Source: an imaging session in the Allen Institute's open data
# A slow see-saw in upper motor cortex, at rest and during licking

Several times a minute, a group of cells near the surface of this mouse's motor cortex became active together, stayed so for two or three seconds, and subsided. One bright cell in the same field did the reverse: it was active most of the time and paused during their larger surges. This see-saw was running before any task began. When water became available, the same cells swung the same way with most bouts of licking.

The session was meant to show something else, a mouse learning to move a water spout with a single neuron. But that neuron's firing had almost no influence on the spout, which advanced whether the cell fired or not. The recording therefore shows what the top of motor cortex does while an animal waits for a reward that is nearly always coming anyway. Its strongest task signal turns out to be a pattern it already produces at rest.

## The circuit and the experiment

The upper layers of motor cortex contain excitatory pyramidal cells, which mostly fire sparsely, and several kinds of inhibitory interneuron, many of which fire much of the time. Besides signals about movement and touch, these cells receive input that conveys how alert the animal is. Two-photon calcium imaging followed one plane of primary motor cortex, 120 micrometres deep and so probably near the border of layers 1 and 2, at 58 frames per second. A red channel, assumed to be insensitive to activity, gave a reference for tissue movement.

The mouse was a male of four and a half months, six days into water restriction and so presumably early in training. It carried the gene-editing enzyme Cas9, and the experimenter described the field as a "knockout site". The records name neither the targeted gene nor the labelled cell types, and this session has no control site. Nothing below can be attributed to a knockout.

The head-fixed mouse rested for two minutes, worked for fifteen and rested for one more. Rest here means only that no task was running. On each trial the spout withdrew, a tone sounded, and the spout then advanced at a speed set by the brightness of one chosen neuron. If it arrived within ten seconds, a lick released water. In published work with this task, mice raise the chosen neuron's activity within tens of trials, and the spout moves in bursts (Daie and colleagues, 2026, preprint).

Of 99 candidate cells, 71 had more signal than noise, and the population counts below refer to these. Some may be dendrites rather than cell bodies. Responses are given as a percentage of a cell's average brightness.

## The chosen neuron did not earn the water

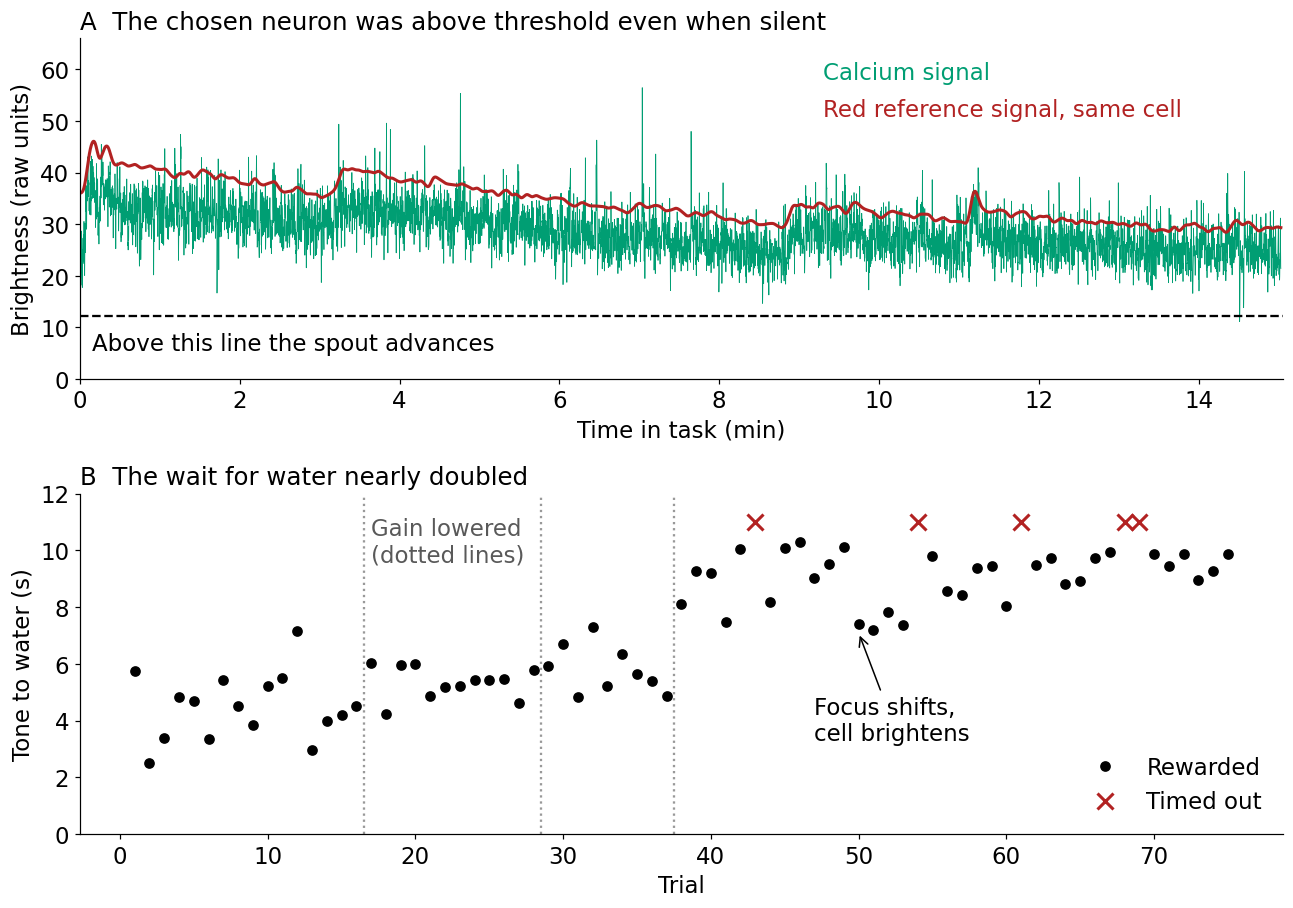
The mouse was rewarded on 70 of 75 completed trials, which looks like mastery. The chosen neuron, however, was nearly quiet. It could be identified because its flicker, unlike that of other cells, predicted the spout's steps about a tenth of a second later. It gave 2.7 detectable calcium transients per minute in both the early and the late trials, compared with 3.8 during the short rest beforehand. Its activity just before reward did not grow. Fifty of the 70 rewards came on trials with no detectable transient at all.

The explanation lies in the threshold. The spout advanced whenever the cell's brightness exceeded 12 units, and the cell typically sat at 28. It was above threshold 99% of the time, and its transients supplied about 1% of the signal that drove the spout. Spikes too small to detect may have added a little.

Speed depended instead on the equipment. The gain between brightness and speed was lowered three times, and the cell dimmed as the focus drifted. From trial to trial its green brightness followed its red reference closely (correlation 0.94). When an abrupt shift of focus brightened it, the spout's travel time dropped from 9.7 to 7.4 seconds. Overall, the median wait for water rose from 5.2 seconds in the first 37 trials to 9.3 seconds afterwards.

The mouse did respond to the approaching spout, touching it with its tongue before water was available on 66 of the 70 rewarded trials. But the neuron's transients bought it almost nothing, so the lack of neural learning says little about this circuit's capacity to learn.

## A minority of cells carries the shared activity

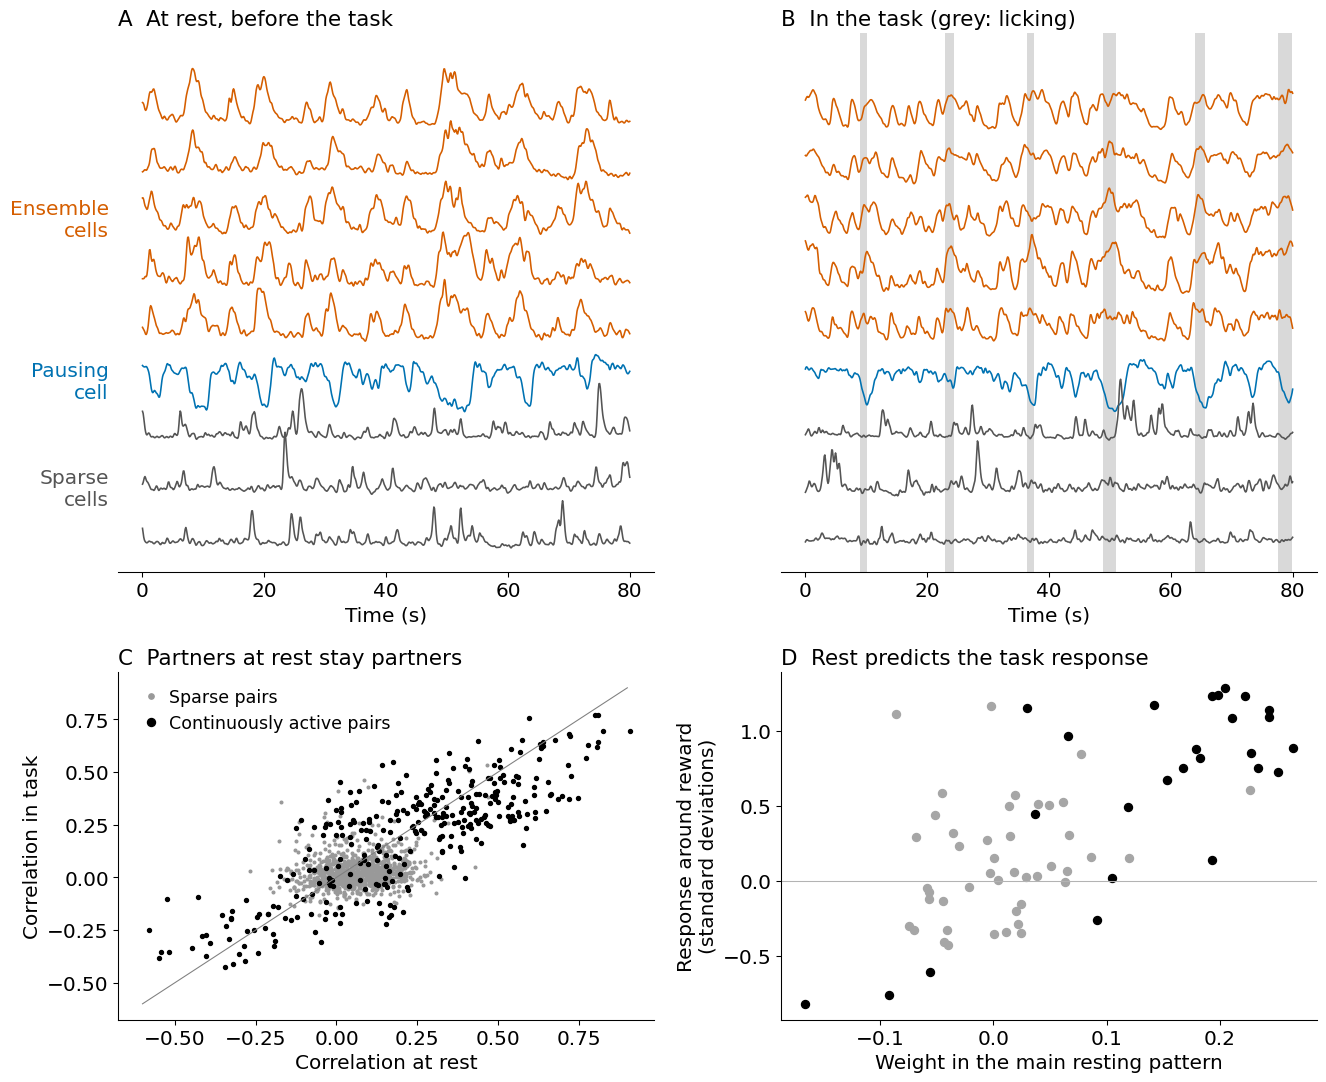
The cells spanned a range between two styles of activity. Forty-five were sparse, giving brief transients from a flat baseline at a median of 3.5 per minute. Twenty-six were continuously active during the task, rising and falling with little time at baseline. These were about 1.6 times as bright, and their fluctuations lasted about twice as long.

The sparse cells were nearly independent of one another, with an average pairwise correlation of 0.03. Even the ten with the cleanest signals were no more alike. The continuously active cells averaged 0.20, and 19 of them formed a closely coupled group, here called the ensemble, whose average was 0.39. Shifting their traces against one another in time gave at most 0.01.

A brain moving under the microscope could imitate such a group, and the tissue did move: red signals swung by a median of 4% around reward. Ensemble cells, however, swung by 33%. In the two members best measured in both colours, a typical ensemble fluctuation changed green brightness by about 15% and red by under 1%. One shift of focus brightened eight members and dimmed eleven, whereas surges brightened them all. Discounting the red fluctuations only lowered their correlation to 0.36, and subtracting the glow of surrounding tissue left it unchanged.

Continuous, shared activity at this depth suggests interneurons, with the sparse cells being mostly pyramidal. That is a guess from the shape of the signals. If it is right, the most conspicuous activity in this patch of cortex is inhibitory.

## The task uses a pattern that exists at rest

The ensemble did not need the task. Its members were almost as correlated during the preceding rest (0.37) as during work. They surged about 7 times per minute before the task, 8.5 times during it and 8 times afterwards, or 4 to 6 times if only large surges count. A typical surge lasted about 2.6 seconds in all three periods. The intervals were irregular, so this was no steady oscillator.

The detail was preserved too. Among the continuously active cells, pairs that were close partners at rest stayed close in the task, and opponents stayed opposed (panel C above). The two sets of pairwise correlations matched at 0.81, or 0.63 for the final rest, which a change of focus disturbed. Sparse pairs matched at only 0.20, although two minutes of rest is a poor sample of such rare firing. A cell's share in the dominant pattern of the first rest predicted its later response around reward, with a correlation of 0.68 across all 71 cells, beyond any of 5,000 shuffles (panel D).

Even during the task, much of the ensemble's activity had no recorded cause. Of 122 surges, 53 came with no recorded lick and were smaller, although licks went undetected between trials and while the spout was out of reach. Trial starts, licks and rewards together predicted only 32% of the variance of ensemble activity in held-out trials.

The likeliest mechanism is a common input tied to arousal or small movements. In other work, noradrenergic and cholinergic axons in cortex follow second-to-second changes of pupil size even in a still mouse (Reimer and colleagues, 2016). Pupil, whiskers and limbs were not measured here, so each resting surge may have accompanied a fidget or a lick at the air. This recording cannot separate arousal from movement.

## One cell signals by pausing

The most striking single cell held a high plateau and interrupted it with deep pauses, falling at its lowest to about a third of its usual level. It opposed the ensemble both at rest (correlation −0.50) and in the task (−0.40, but only −0.23 away from licking). Larger surges brought deeper pauses, and some small ones brought none. The cell dipped during licking on 54 of the 65 rewarded trials examined, with an average fall of 33% over all 65. A second bright signal resembled it (correlation 0.63) and fell by 20%; this could be another cell or part of the same one. Two further continuously active cells dipped more weakly, one of them probably through tissue movement.

The pause came after the surge. At the start of licking, the pausing cell was halfway down about 0.45 seconds after the ensemble was halfway up. Inhibition by ensemble members would produce that order. So would a common input with opposite effects on the two, because calcium signals fall more slowly than they rise.

There are precedents for both sides of this see-saw. In visual cortex, some interneuron subtypes are most active during arousal and others during rest, and the difference goes with their acetylcholine receptors (Bugeon and colleagues, 2022). In the hippocampus, basket cells containing the peptide cholecystokinin are active at rest and fall silent during running (Dudok and colleagues, 2021, reviewed by Rozov and colleagues, 2024). The pausing cell may be a rest-preferring interneuron of this general kind. If so, a large surge would swap one source of inhibition for another.

## The surge goes with licking and does not need water

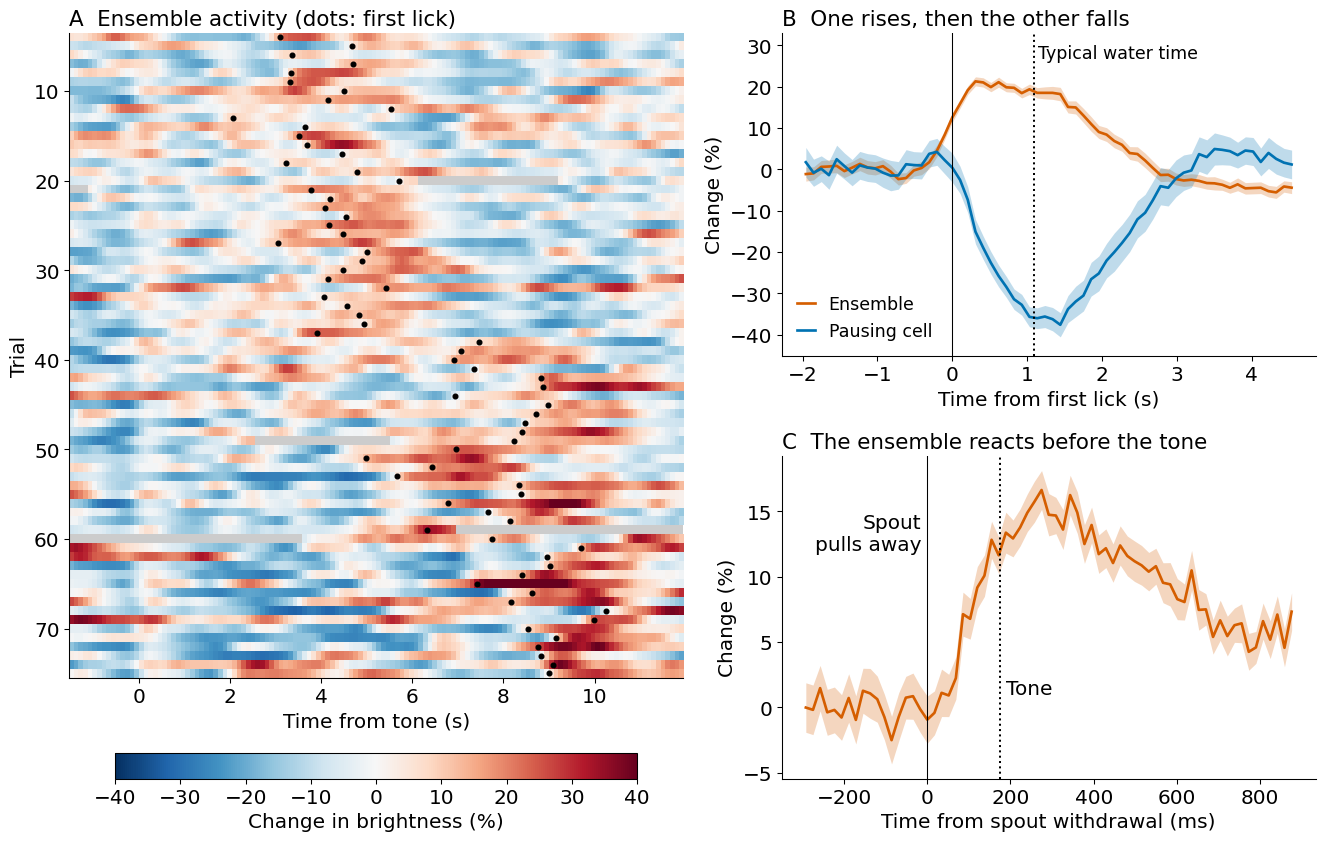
The lengthening wait separated time in the trial from the animal's action, and the ensemble followed the action. In panel A its surge moves later as the first lick does (grey stretches are omitted shifts of focus). Time since the tone predicted about 6% of the variance of ensemble activity in held-out trials, whereas time relative to the first lick predicted 29%. Once the spout slowed, no reliable rise remained at the old reward time, even in the first twelve slow trials.

The surge began about 0.2 seconds before the tongue first touched the spout, and so more than a second before the water, which typically came 1.1 seconds after first contact. It averaged 19% over the first second of licking, was significant in all 19 cells, and appeared on 62 of 65 trials. Contacts stopped about 0.7 seconds after the water, and the ensemble was back at its earlier level 1.5 seconds after the water.

On the five trials that timed out, the mouse licked and got nothing. The ensemble still rose by 28%, compared with 23% on rewarded trials in the same slow half of the session. Five trials are few, but they show that water was not required.

Interneurons containing the peptide VIP are natural candidates for the ensemble, since they are superficial, follow arousal and respond to reward and punishment across the cortex (Szadai and colleagues, 2022). The surge here, though, preceded the outcome. It fits the effort or excitement of reaching for the spout better than a report of reward. Because the tongue only registered once the spout was near, the cells could also be responding to the spout meeting the whiskers.

## The same cells react within a tenth of a second

Although its surges were slow, the ensemble could be fast. At the start of each trial it gave a brief response that looks at first like a response to the tone. In fact it began about 85 milliseconds after the spout was commanded to withdraw, some 90 milliseconds before the tone, and had reached roughly three quarters of its height when the tone came (panel C).

This response peaked at about 16% and appeared on 63 of 70 trials. It involved 21 of the 71 cells, including 15 of the 19 ensemble members but only three sparse cells. The pausing cell barely changed, so a brief activation of the ensemble was not enough to produce a full pause. That counts somewhat against a simple, strong inhibitory link between them.

The tissue itself jolted about 100 milliseconds after the command, as if the mouse flinched. The jolt blurs the exact onset but does not explain the response, which outlasted it and peaked equally high whether the jolt brightened or dimmed a cell. The sound or touch of the retreating spout, or the flinch itself, probably reaches these cells through a fast pathway. The cells that surge slowly thus also react to abrupt events, while most sparse cells do not.

## Late in the session the ensemble sank lower between bouts

From about trial 50, a boundary chosen after the fact, the surge at licking doubled from 14% to 30%, and it grew in 18 of the 19 cells. This could pass for a strengthened response, but the peaks were no higher. In raw brightness they fell by 7%, matching the 8% dimming of the sparse cells, while the level just before licking fell by 19%. The contrast grew because the ensemble was quieter while the mouse waited.

The longer wait does not explain this by itself, since trials 38 to 49 were already slow and had surges of only 9%. Licks per bout hardly changed, from 11.2 to 11.8. The change did begin near a shift of focus, which calls for caution. However, it was equally large in cells that the shift brightened and cells that it dimmed, and a similar shift earlier in the session had no such effect.

A plausible guess is that the mouse, having drunk nearly fifty rewards or grown used to the longer wait, relaxed until the spout came close. A response can then double without any connection becoming stronger.

## Sparse cells fire in two waves

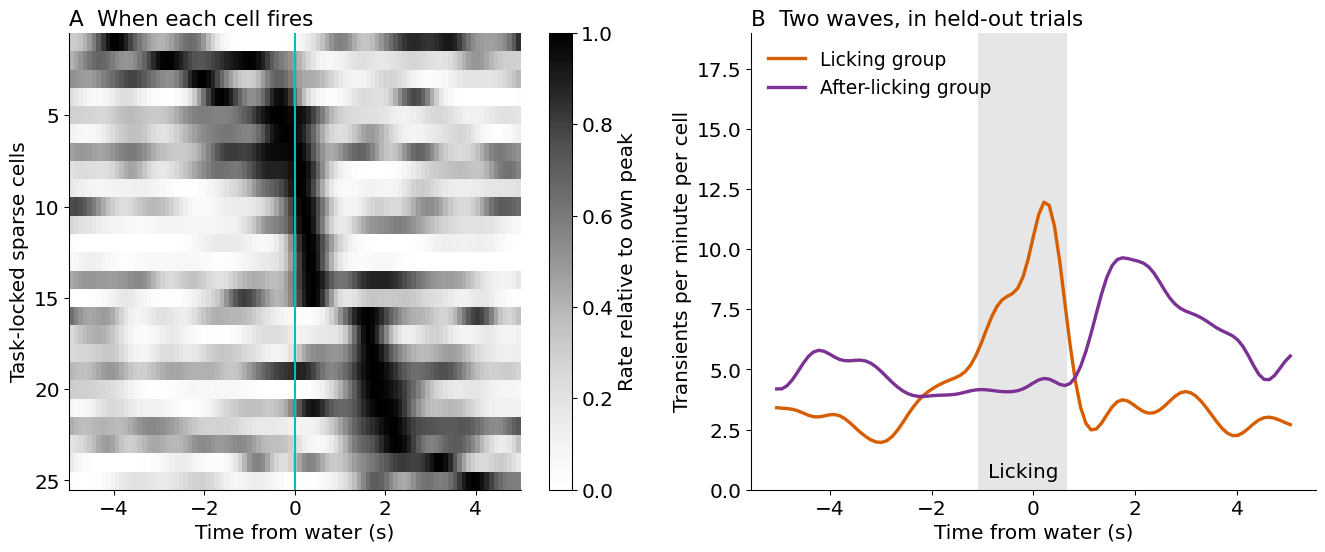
The sparse cells were no more active in the task than at rest, with medians of 3.5 and 3.3 transients per minute. But 25 of the 45 timed their firing to the trial (fewer if only large transients count), mostly in two waves. Eleven peaked within half a second of the water, during licking. Eight peaked 1.5 to 2.5 seconds after it, once contacts had stopped and the pausing cell was recovering. None peaked in between.

When cells were grouped on half the trials and measured on the rest, the first wave rose from about 3 to 12 transients per minute and the second from 5 to 10. Single cells were unreliable. The median task-locked cell fired in its preferred two seconds on only one trial in five, and only 12 of the 25 had the same peak time, to within a second, in both halves of the trials.

The second wave might be a rebound as the ensemble releases its targets. Against this, those cells showed no increase after 29 surges that occurred away from licking, although such surges were smaller and briefer. Swallowing or settling after a drink is another possible trigger, though neither was measured.

The 20 sparse cells without detectable task timing were not silent, and half of them were sensitive to the ensemble's state. Across all 45 sparse cells, 15 fired more when the ensemble was high and 13 fired more when it was low. Their mean rate was almost the same in the two states, 5.1 and 4.9 transients per minute. The see-saw therefore went with a change in which cells fired, with little change in the total. This would fit a shift of inhibition from some targets to others better than a general release from it.

## What this session leaves us with

In this one field of one mouse, about a quarter of the usable cells shared a slow fluctuation, one clearly opposed it, and licking recruited the same arrangement that appeared at rest. The cell types, the input that drives them and any part played by the gene editing remain unknown. Cell positions were unavailable, so it is also unknown how the ensemble is laid out among the sparse cells. Identifying the pausing cell and its 19 counterparts by their molecular markers, while tracking pupil and face, would test the central guess: that two inhibitory populations take turns as the animal moves between waiting and acting.

